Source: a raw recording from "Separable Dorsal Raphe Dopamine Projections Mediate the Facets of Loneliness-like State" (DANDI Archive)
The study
The authors image central amygdala neurons in freely moving DAT-Cre mice whose dorsal raphe dopamine neurons express red-light-gated ChrimsonR or control tdTomato. They ask how this dopamine input and social isolation affect the way amygdala neurons represent social and non-social stimuli.

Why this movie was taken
It is one of many sessions recorded group-housed, with or without red light, and after 24 h isolation; this excerpt was not chosen for its content. Male C408 (subordinate, ChrimsonR) was isolated for 24 h; red light was off. Neurons express GCaMP7f (brighter when active), filmed by one-photon miniature microscope through a GRIN lens. Left: spatially filtered fluorescence. Right: same field, each pixel minus its 25th percentile in this clip, lightly smoothed. An outer ring is the lens rim and may flicker with motion; dark halos round active cells come from the filter. The clip starts 8.4 min into a 16 min session, by protocol with a juvenile mouse and an object present; approach times are not given. 200 frames, 0.3 s apart (six raw frames averaged), cover 0 to 59.7 s. The authors band-pass filtered and motion-corrected the movie; bleaching is uncorrected. Scale and orientation are unknown.

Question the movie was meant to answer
Which amygdala cells, if any, change fluorescence during this minute, when, and where in the field?

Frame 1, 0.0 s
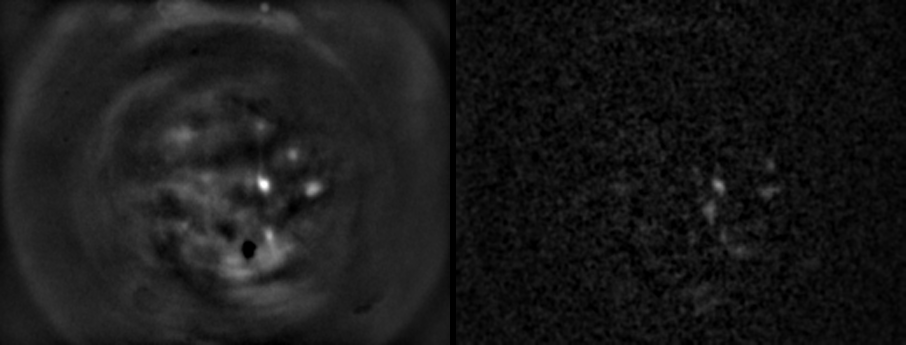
The central amygdala is a largely GABAergic nucleus whose neurons inhibit one another and project to brainstem and forebrain targets that shape defensive, appetitive and social behaviour. Dorsal raphe dopamine neurons are among its inputs. Their dopamine acts through G-protein-coupled receptors, so it probably adjusts excitability over seconds, and in other work these neurons also co-release glutamate. When an amygdala neuron fires, calcium enters through voltage-gated channels and GCaMP7f brightens quickly, then fades over roughly a second or more after a burst. With red light off, ChrimsonR is not driving the raphe cells, so any activity here reflects the isolated male's own circuit with a juvenile and an object available.

At the start, activity is sparse. One compact central neuron is brightest and also stands above its own low baseline, so it is probably firing or still clearing calcium from recent spikes. A dimmer neighbour beside it is raised too, although it is inconspicuous in the filtered fluorescence. Two cells to the side of this pair look bright but exceed their baselines only slightly, so much of their brightness may reflect expression, focus or steady calcium. Weak patches near the dark, non-fluorescent spot could be out-of-focus cells or neuropil. Most of the field is quiet, and one frame cannot tie this to behaviour.

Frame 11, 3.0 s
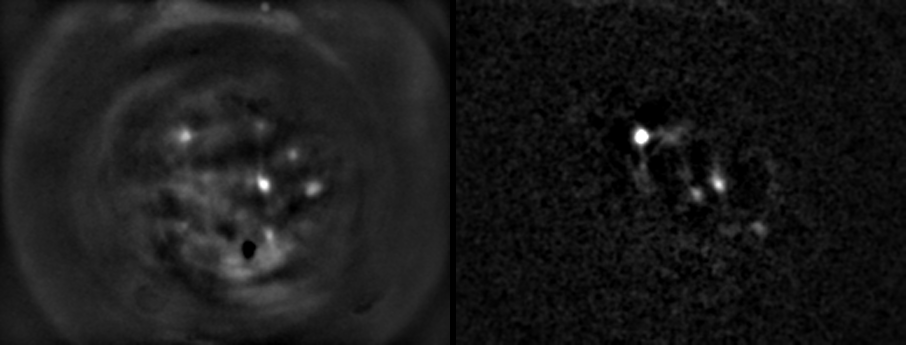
A previously quiet neuron across the field from the side pair has just begun a strong calcium transient. It was near baseline at 2.4 s and is the largest rise in the field by 3.0 s, a step that suits a burst of spikes opening voltage-gated calcium channels. The rise is compact and the rest of the field does not shift with it, so a firing cell explains it better than motion. A dim fan and a thin strand lead from it as it peaks, perhaps dendrites filling with calcium or the filter shaping nearby neuropil. A small spot close to the central neuron was already climbing by 2.1 to 2.4 s, before this burst, so the burst did not start it.

The central neuron climbs over the first 1.5 to 2 s and stays high, longer than one brief burst would usually last, so it is probably still firing. The dimmer neighbour noted at the start has faded, and the new spot lies elsewhere, so it is probably another cell. A patch beside the dark spot jumps at 0.6 s while the rim is quiet, then fades smoothly and is almost gone by 3.0 s, so it is more likely a calcium transient than motion.

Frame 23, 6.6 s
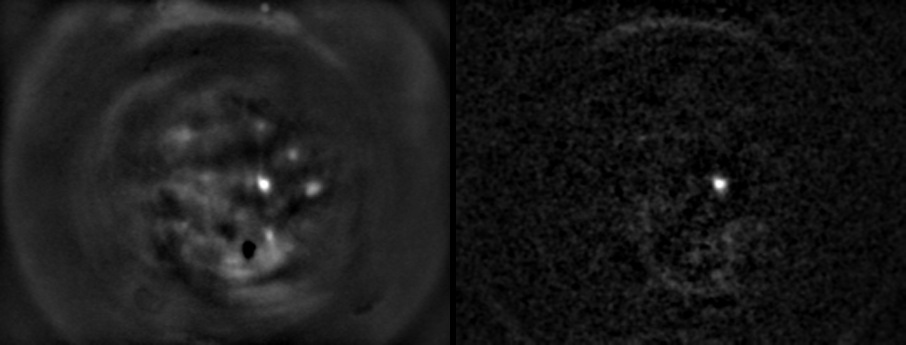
The neuron across the field has stopped its burst and is clearing calcium. It peaks at 3.0 to 3.3 s, falls to about half by roughly 4 s and is back near baseline by 6.0 s. A fast rise and a fall over about two seconds suit one brief burst followed by calcium extrusion and GCaMP7f unbinding. The small spot beside the central neuron does not peak until about 3.9 s and is almost gone by 5.4 s, so it neither rises nor decays in step with that burst; this weakens the case for a common drive. A further weak source, between the side pair and the dark spot, peaks near 3.6 s and fades slowly to about 7 s.

A different cell, at or just beside the smaller of the two side cells, rises between 4.2 and 4.8 s and has faded by 6.0 s. The central neuron outlasts them all, staying raised through 6.6 s, which probably needs continued spiking. Such staggered activity could reflect separate inputs or local inhibition, which these frames cannot distinguish. The faint haze around the dark spot at 6.6 s appears with rim flicker, so it is probably motion.

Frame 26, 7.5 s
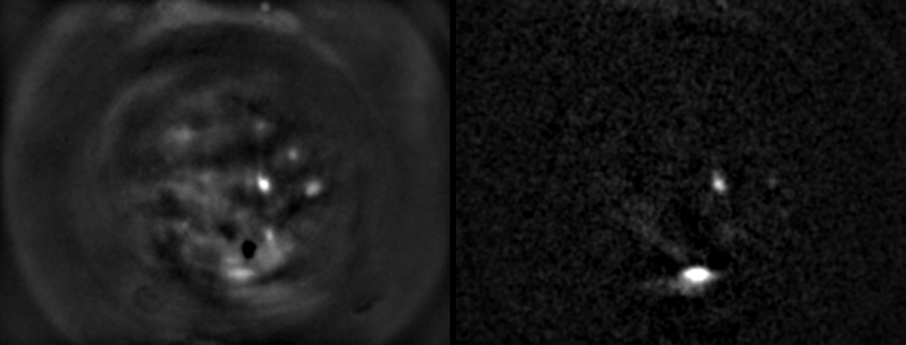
A neuron beside the dark spot, quiet until now, has started a strong calcium transient that is still building. Only a faint arc of haze lies there at 6.9 s; a compact core stands out by 7.2 s and is much brighter by 7.5 s, now the largest rise in the field. Stepwise growth over about 0.6 s suits a burst of spikes adding calcium faster than the cell can clear it. The lens rim quietens as this core grows, so firing explains it better than motion. Its sideways stretch and dim skirt could come from dendrites, a second cell or lens-edge blur.

The haze at 6.6 s, which I put down to motion, sharpens at 6.9 s as the rim fades, so some of it may have been local tissue signal.

The central neuron dims modestly but stays well above baseline, so its firing has probably slowed rather than stopped. The decline overlaps the new burst, but inhibition between them is only a guess.

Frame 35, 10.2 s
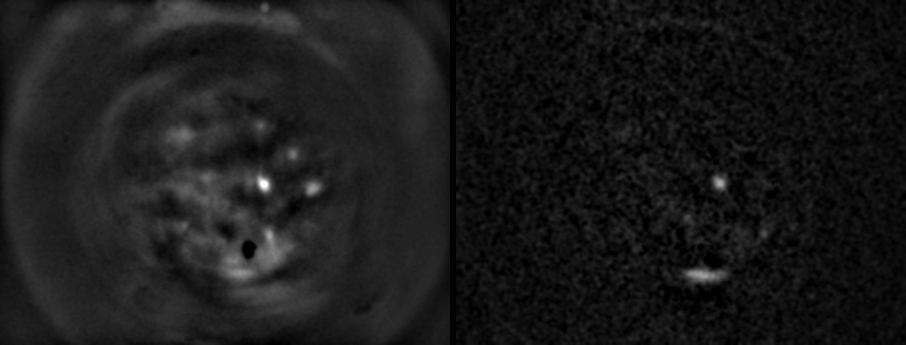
The neuron beside the dark spot has ended its strongest firing and is clearing calcium, though more slowly than the cell across the field did. Its core is still intense at 7.8 s, weakens from 8.4 s, and remains above baseline at 10.2 s. That long tail could reflect a larger calcium load or a few continuing spikes.

The active patch does not simply dim in place. Its far end lengthens and curves along the dark spot between 7.5 and 8.4 s as the core starts to fall, leaving an even band, while the skirt on the opposite side fades. A second, later source, either a neighbouring cell or a dendrite, explains this better than one cell body decaying alone, although a slight focus shift at this dark edge could contribute. The faint streak beyond the spot at 7.8 to 8.4 s is too brief to assign to a cell.

The central neuron sinks further until about 9.0 s, then holds at a lower level, suggesting weaker but continued firing. Its levelling off as the band keeps fading gives no clear support for inhibition between them.

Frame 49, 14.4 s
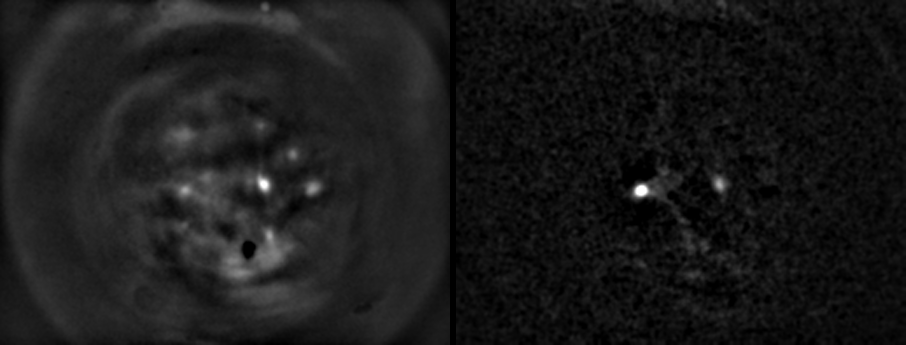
A second neuron on the far side of the field from the side pair fires a strong burst. It is at baseline at 13.8 s and the largest rise by 14.4 s, so many spikes probably loaded it with calcium within 0.6 s. It is not the far-side cell that burst at 3.0 s: that one lies about five cell widths away and stays at rest now. A dim fan and a thin strand run from the second neuron toward the dark spot, perhaps a dendrite filling with calcium, although active neuropil or the filter's halo shaping background could contribute.

Beside the dark spot, a second patch appears at 10.8 s as the first fades, matches or exceeds it by 11.7 s, and both are nearly gone by 13.8 s. This delayed rise strengthens the case for two sources, though one cell's processes or a focus shift remain possible. A small spot between there and the central neuron peaks weakly at 11.7 s.

The central neuron stays moderately raised throughout, suggesting continued firing largely independent of these bursts.

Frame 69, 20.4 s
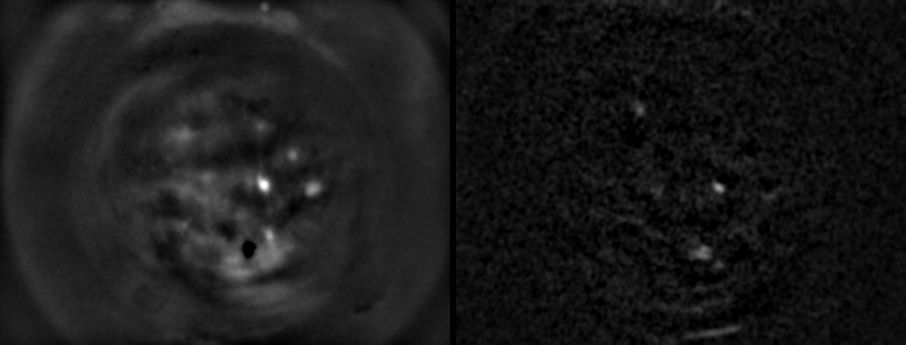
The second far-side neuron has ended its burst and cleared its calcium load: still clearly raised at 15.3 s, it is near baseline by 16.5 s, so firing was probably brief. Its fan and strand vanish by 15.3 s while the cell stays bright. Thin dendrites can clear calcium faster than a cell body, but separate neuropil activity or a filter effect fits too.

The strongest new event is a compact cell just outside the gap between the side pair, which fires at 18.6 s. It jumps from near baseline within one frame, halves in about 0.5 s and is gone by 19.8 s, as a short burst would. The same place was weakly raised in the first 2 s. A fainter spot farther out at 17.4 s is gone by 18.3 s and is separate.

The central neuron remains raised, slightly stronger around 16.5 to 17.4 s, then weaker from 18.3 s, so its firing has probably slowed again.

The late patch overlapping the dark spot, and a faint distant spot at 18.3 and 20.4 s, accompany streaks at the lens edge. Displacement may contribute to both, but weak out-of-focus activity cannot be excluded.

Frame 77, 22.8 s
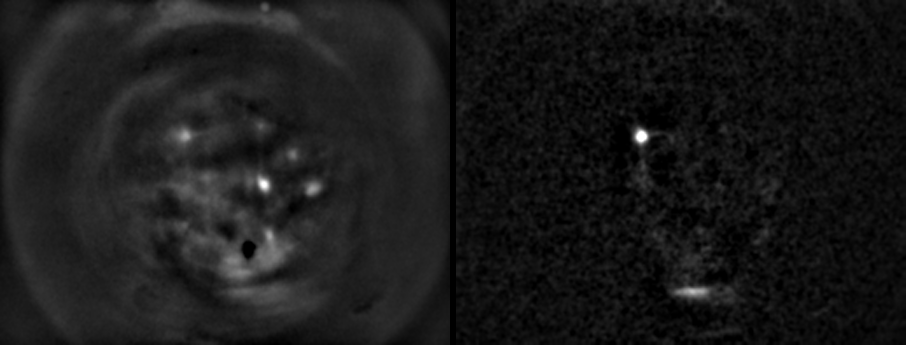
The first far-side neuron, the one that burst at 3.0 s, has fired again and its calcium is still rising. It is barely above baseline at 21.9 s, clear by 22.5 s and intense by 22.8 s, so spikes are probably adding calcium faster than it can be cleared. It sits exactly where the 3.0 s burst did, well away from the neuron of 14.4 s, which is at rest now. A dim strand leaves the cell along the same line as at 3.0 s. Its return supports a dendrite, though a filter effect that recurs with each burst remains possible.

A flat bar near the lens edge also brightens, from 22.2 s to a peak at 22.8 s. A shift of the tissue there accounts for little of it, so it is more likely a calcium transient in an active cell or neuropil, flattened by the lens edge.

The central neuron declines and reaches its low baseline by 22.5 s, so its sustained firing has probably stopped or become very sparse. What brightness it keeps is resting fluorescence. Its decline began before the far burst, so that burst did not start it.

The patch over the dark spot gives way to one at its edge by 21.3 s, which then fades; a weak transient there is possible.

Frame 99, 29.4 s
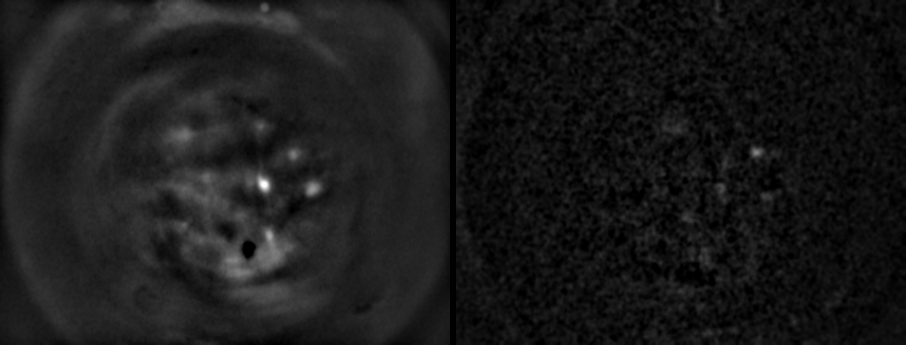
The first far-side neuron has ended its burst and cleared most of its calcium within about a second. It is intense at 22.8 s, faint by 24.0 s and at baseline by 24.9 s. This burst was smaller than its earlier one at 3.0 s and fell a little faster, so it probably held few spikes after its peak. The network then becomes very quiet, with no strong new transient from 24.9 to 28.2 s.

The bar near the lens edge fades smoothly, halving by about 24.6 s and lasting several seconds. That is the course of a slowly cleared calcium load rather than of movement, although its brief, broader return at 28.2 s could include a shift. The arcs around the dark spot at 24.0 s last too briefly to assign.

The central neuron is slightly above its baseline from 24.9 s, most clearly at 27.3 s. Sparse spiking could explain this, but a small shift of so bright a cell would look similar. By 29.4 s a weak compact signal has appeared on the outer flank of the smaller side cell, where a transient occurred near 5 s, so it is probably a neighbouring cell firing again.

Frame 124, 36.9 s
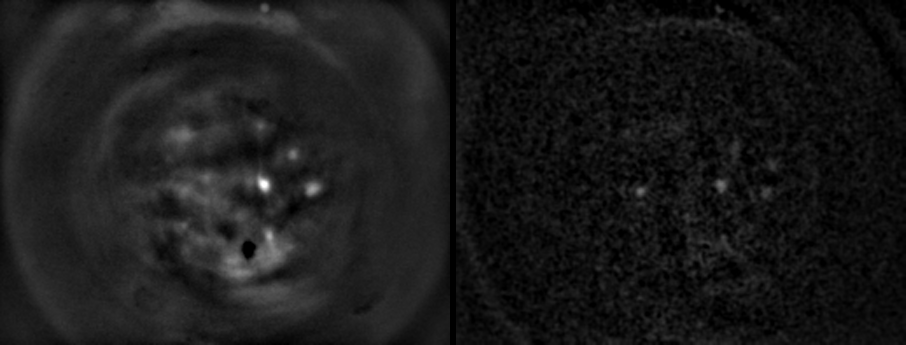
The second far-side neuron, the one that burst at 14.4 s, has fired three bursts and is now clearing calcium from the latest. It is quiet at 29.4 s, intense at 30.6 s, half cleared by 31.8 s, then jumps to its highest level at 32.1 to 32.4 s. It nears baseline by 34.5 s, bursts again at 35.1 to 35.4 s and is faint at 36.9 s.

Its strand reappears at 30.6 s, ending at a compact spot. The spot was already rising at 30.0 s, before the neuron fired, so it is probably a separate source that the strand merely reaches. A patch beside the dark spot jumps at 30.3 s, in the place of the burst seen near 7.5 s, and is probably the same cell; it fades by 34.5 s. Shared input could recruit the three in quick succession. The strand is only faint at 32.1 s, during the largest burst, and absent at 33.0 and 35.7 s, which weakens a simple filter explanation.

The central neuron is again weakly raised from 31.8 s, probably from sparse spiking. The signal flanking the smaller side cell is gone by 30.6 s. A brief rise at 35.7 s lies farther out, in the cell that fired at 18.6 s.

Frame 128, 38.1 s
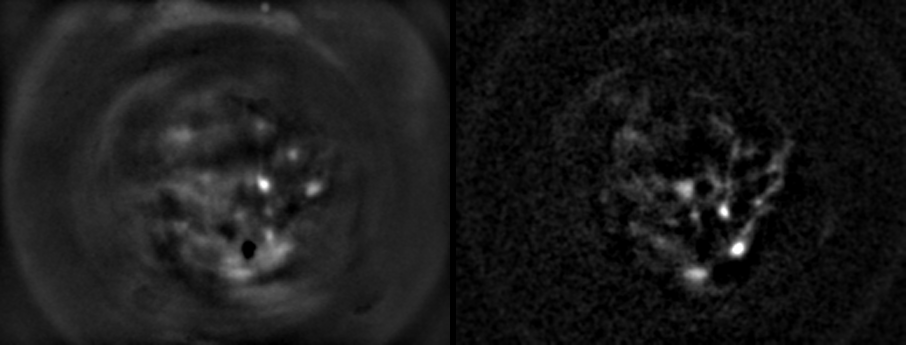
Several amygdala sources switch on almost together, the broadest recruitment so far. After a lull at 37.2 to 37.5 s, a neuron at the edge of the dark spot nearest the side pair brightens sharply by 37.8 s, with a faint process leading past the side pair. By 38.1 s that process is branched and clearer. A patch on another side of the dark spot, a compact cell between it and the central neuron, and a cell beside the central neuron have also brightened.

Shared excitatory input probably drives several cells to burst within about 0.3 to 0.6 s. The branches could be calcium-filled dendrites, but active neuropil outlined by vessels or the filter is also plausible. Movement may contribute to the widespread haze; the weak rim signal and unequal growth of compact sources favour activity.

The central neuron is weakly raised until 37.8 s, then no longer stands out, although surrounding filter halos may mask it. The second far-side neuron has nearly returned to baseline by 37.5 s, and neither far-side cell clearly joins.

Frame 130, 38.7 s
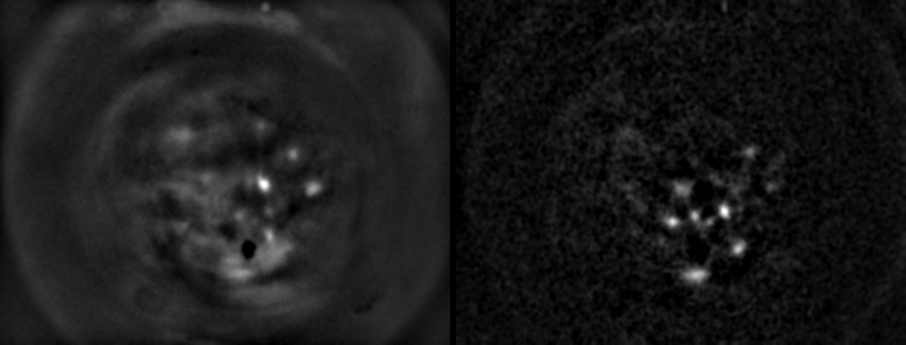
The recruitment is now passing from a brief, widespread surge to a staggered set of active cells. The neuron at the edge of the dark spot is already clearing calcium, falling at each step from 38.1 s. The patch on another side of the spot peaks near 38.4 s, and the compact cell toward the central neuron stays bright, probably through continued spiking. A cell on the flank away from the side pair builds through 38.4 and 38.7 s, and a smaller source between it and the compact cell also strengthens. The smaller side cell rises modestly, while the patch beside the central neuron weakens.

The branches fade by 38.4 s and are almost gone by 38.7 s. Thin dendrites could clear calcium this fast, but the haze fades with them, so brief neuropil activity or movement may have contributed. The compact cells persist or grow as it clears, which strengthens the case for firing. Shared input followed by different firing durations is plausible, but these frames cannot identify its source.

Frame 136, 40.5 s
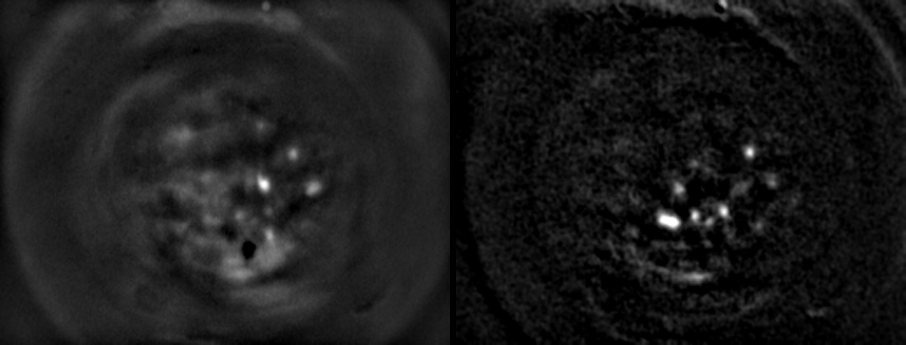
The network is settling into a smaller set of active cells, with new firing replacing the earlier surge. The compact cell between the dark spot and the central neuron jumps to its brightest by 39.0 s, holds to 39.3 s, then decays, so it probably fired a second burst. At 39.0 s two long, curved processes appear, one leading from this cell and the other passing outside the side pair. They fade at 39.3 s and vanish by 39.6 s. Their return without the earlier haze or strong rim signal favours calcium-filled neurites over movement, although ownership of the outer one is unclear.

The source on the flank away from the side pair grows and elongates into two joined lobes that stay bright, suggesting a second cell has joined it. The smaller side cell climbs until about 39.9 s and stays high, probably through sustained spiking.

The neuron at the dark spot's edge has cleared its calcium by 39.6 s. The patch beyond the spot dims too, but its stretching at 40.5 s comes with rim motion.

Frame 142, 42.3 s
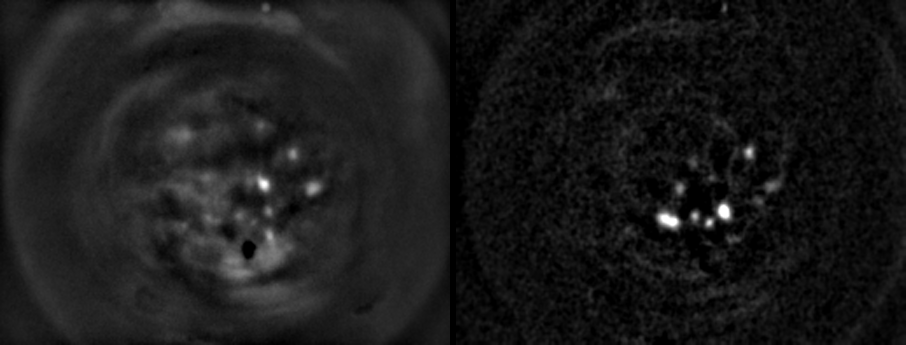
The compact cell between the dark spot and the central neuron has fired another strong burst. It clears calcium until about 41.4 s, stays low at 41.7 s, then jumps to one of the field's brightest signals by 42.0 s and remains intense at 42.3 s. Curved processes return with this jump, one inside and one outside the side pair, and a signal at the larger side cell strengthens where the outer one passes. They fade by 42.3 s while the compact cell stays bright, which argues against a simple filter halo. Repeated pairing with its bursts suggests dendrites of this cell, or neurites sharing its input.

The two-lobed source stays very bright throughout, so both contributors are probably still spiking. Of the two small sources between it and the compact cell, the nearer declines after about 41.4 s, while the other strengthens by 41.1 s and persists. The smaller side cell remains raised but weaker. The patch beyond the dark spot fades as rim motion subsides, supporting displacement.

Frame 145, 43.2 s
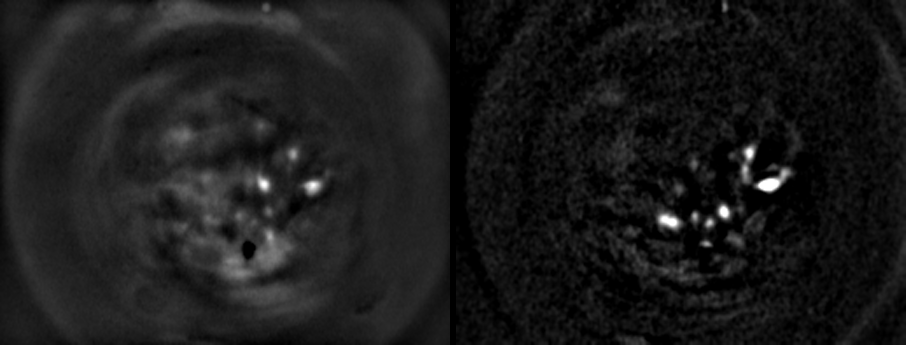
The larger side cell, bright but near its own baseline for most of the clip, has now fired a strong burst. It is weakly raised at 42.3 and 42.6 s, stronger by 42.9 s and the most intense source by 43.2 s, so spikes are probably loading calcium faster than the cell clears it. The weak rise at 42.3 s, which I linked to the outer process, may partly have been this cell beginning to fire.

As it peaks, a short process extends from its outer end, and another runs inward from the smaller side cell, faint at 42.9 s and clear by 43.2 s. These could be calcium-filled dendrites, but the burst's dark filter halo may sharpen their outlines.

The compact cell is clearing calcium slowly, while the two-lobed source stays very bright, so its contributors probably keep spiking. A weaker neighbour of that source fades. Arcs beyond the dark spot strengthen with the rim and are probably motion.

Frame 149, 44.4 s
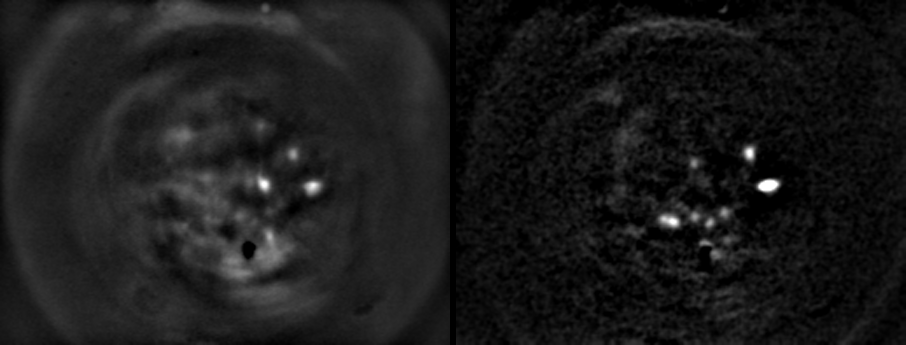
The larger side cell has passed its calcium peak and begun to clear, and the fine processes around it fade with it. Its core looks uniformly intense through 44.4 s only because the baseline-subtracted view saturates; the filtered fluorescence peaks at 43.5 s and is about a third lower by 44.4 s, so the main burst has probably ended soon after 43.5 s. At 43.5 s the process that I described as running from the smaller side cell reaches the larger cell's inner end, so it may be a dendrite of the larger cell instead. This process and the outer one fade from 43.8 s and are essentially gone by 44.4 s, while the cell still holds most of its load. Thin dendrites clear calcium faster than a cell body, which fits, although a weakening filter halo could also erase them.

The compact cell keeps clearing calcium and is faint by 44.4 s, with no new burst. The two-lobed source dims only modestly and the smaller side cell stays raised, which suggests continued spiking. The two small sources beside the compact cell persist weakly. Arcs beyond the dark spot subside, again favouring motion.

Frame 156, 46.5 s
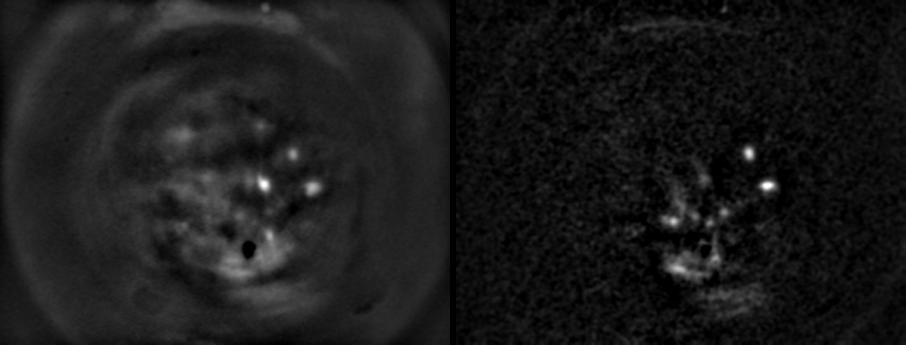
The larger side cell keeps clearing its calcium load: it has fallen to half its peak by 45.0 s and to about a quarter by 46.5 s, a smooth decline that suggests firing has ended or become sparse. The smaller side cell stays raised and the two-lobed source weakens, most clearly by 46.5 s.

Other cells fire briefly meanwhile. A source against the dark spot itself brightens at 44.7 s and is already fading at 45.0 s. It lies more than two cell widths from the neuron active at 37.8 s, so it is a different source. The compact cell fires again by 45.6 s, more weakly than before, with its nearer small neighbour up too. A cell beside the central neuron peaks at 45.9 s as they persist, then all three fade; it is not the cell that rose there at 38.1 s. This close sequence suggests loosely shared input, though chance overlap is possible.

At 46.5 s a broad band beyond the dark spot, a thin strand along its edge and streaks near the two-lobed source appear together. The rim stays weak, which favours neurite or neuropil activity, but a focus shift cannot be excluded from one frame.

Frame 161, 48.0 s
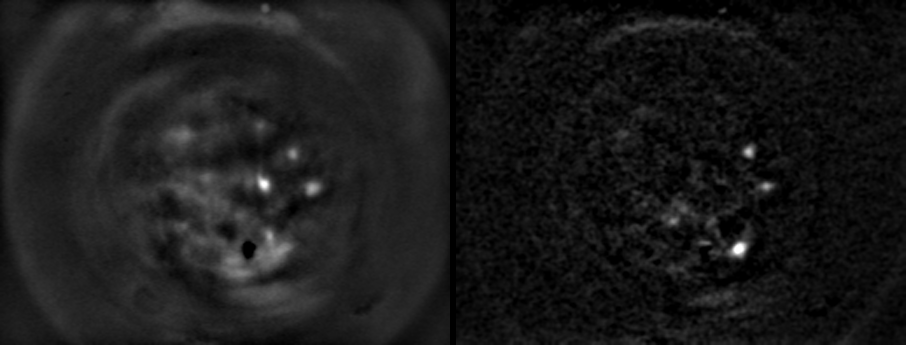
A neuron beside the dark spot, on the side facing the side pair, has just begun a strong burst. It is a faint spot at 47.7 s and the field's brightest signal by 48.0 s, so spikes are probably loading calcium much faster than it is cleared. Its compact, bright core argues against motion, although the rim also strengthens. It sits in the same place as the cell that burst at 37.8 s, so it is probably that neuron firing again; the source of 44.7 s lay elsewhere and is not involved.

The earlier active set is winding down. The larger side cell keeps clearing calcium and by 48.0 s is dimmer than the smaller one, which falls more slowly and may still be spiking sparsely. The two-lobed source narrows to its inner lobe by 47.4 s, which supports two contributors, and its small neighbours fade away.

The strand and streaks of 46.5 s are gone by 47.1 s, while the band beyond the spot decays gradually to 47.7 s without following the rim. That favours calcium clearance in neurites or neuropil over a focus shift.

